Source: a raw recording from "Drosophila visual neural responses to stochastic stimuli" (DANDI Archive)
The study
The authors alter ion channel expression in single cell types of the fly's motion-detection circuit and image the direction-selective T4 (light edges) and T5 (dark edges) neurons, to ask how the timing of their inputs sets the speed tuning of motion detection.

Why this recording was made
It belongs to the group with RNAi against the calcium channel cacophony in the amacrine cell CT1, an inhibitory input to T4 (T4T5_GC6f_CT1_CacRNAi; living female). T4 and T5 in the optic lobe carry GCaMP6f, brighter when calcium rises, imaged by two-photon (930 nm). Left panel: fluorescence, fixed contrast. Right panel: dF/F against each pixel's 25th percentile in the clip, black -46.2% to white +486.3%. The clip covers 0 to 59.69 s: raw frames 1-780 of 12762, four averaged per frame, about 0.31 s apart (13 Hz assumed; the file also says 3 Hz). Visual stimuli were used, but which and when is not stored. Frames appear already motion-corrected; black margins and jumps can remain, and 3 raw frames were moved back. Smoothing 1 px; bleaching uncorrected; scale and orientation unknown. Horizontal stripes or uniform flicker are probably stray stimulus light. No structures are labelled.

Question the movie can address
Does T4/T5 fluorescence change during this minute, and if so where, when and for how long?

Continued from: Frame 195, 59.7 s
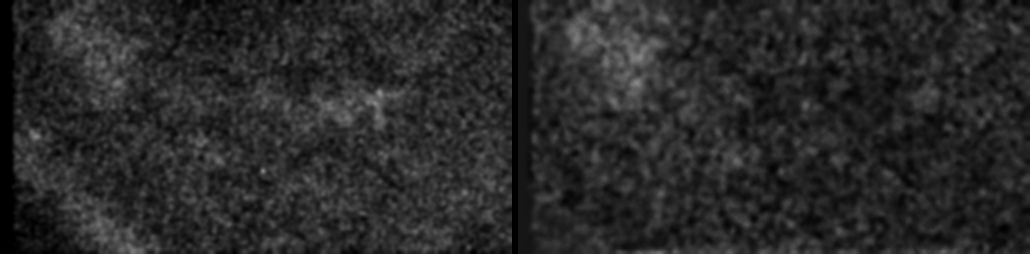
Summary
T4 and T5 neurons detect moving light and dark edges by comparing differently timed inputs from neighbouring points of the eye. CT1 supplies part of the inhibition, to both cell types and through columnar terminals that act independently (PMC7069908); cacophony knockdown there should weaken or retime it. In this clip T4/T5 processes mostly rest and respond in brief waves that pass between neighbouring sites. From 10.8 to 13.2 s a strong wave runs from the edge-band side through the central cluster, and from 23.4 to 25.2 s a weaker one follows the same path. From 33.2 to 36.3 s a strong wave crosses a row of patches beside the cluster in the opposite direction, and from 46.8 to 47.7 s a weak one repeats it. A fifth begins at 59.4 s where the first began. An even background light, equally strong where there is no tissue, rises around the first, third and fifth waves and falls around the second and fourth. It is probably leaked stimulus light, so these look like light, dark, light, dark and light edges.

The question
Yes. T4/T5 fluorescence changes in five episodes, near 11, 24, 34, 47 and 59 s. The first and second involve a row of processes ending in the central cluster and spots beyond it. The third and fourth mainly involve the row beside it; the third starts with the cluster's far end. The edge band and thin strands respond strongly in the first and third. Each site stays bright for tenths of a second to about a second, and each complete wave lasts about 1 to 3 s on the assumed 13 Hz. Other flies of the study, including a control, show the same rise and fall of background light, and most respond at similar times, so a shared stimulus is very probably the cause. The exact stimulus is not stored, and this clip cannot show speed tuning or any effect of CT1.

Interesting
First, each of the two rows is crossed in one direction by a strong wave as the light rises and by a weaker wave in the same direction as it falls. T4 and T5 axons sharing a preferred direction end in the same lobula plate layer (PMC5582866), so the rows may be two layers with opposite preferences. Confidence is moderate; edges of known direction and polarity, with layer markers, would test it.

Second, the edge band and the thin strands progress one way in the first response and the other way in the third, and the band hardly responds as the light falls. A layer of T4 dendrites holding all four subtypes, joined to the lobula plate by axons, would behave like this. Confidence is low to moderate; single-cell labelling or faster volume imaging would help.

Third, the cluster's resting signal is about half as strong in the second bright period as in the dark period before it. Once the added light is removed, the change remains, while other tissue stays nearly constant. Resting calcium following light level is a better explanation than depth drift alone, but a calcium-independent second fluorophore, repeated trials and control flies are needed.

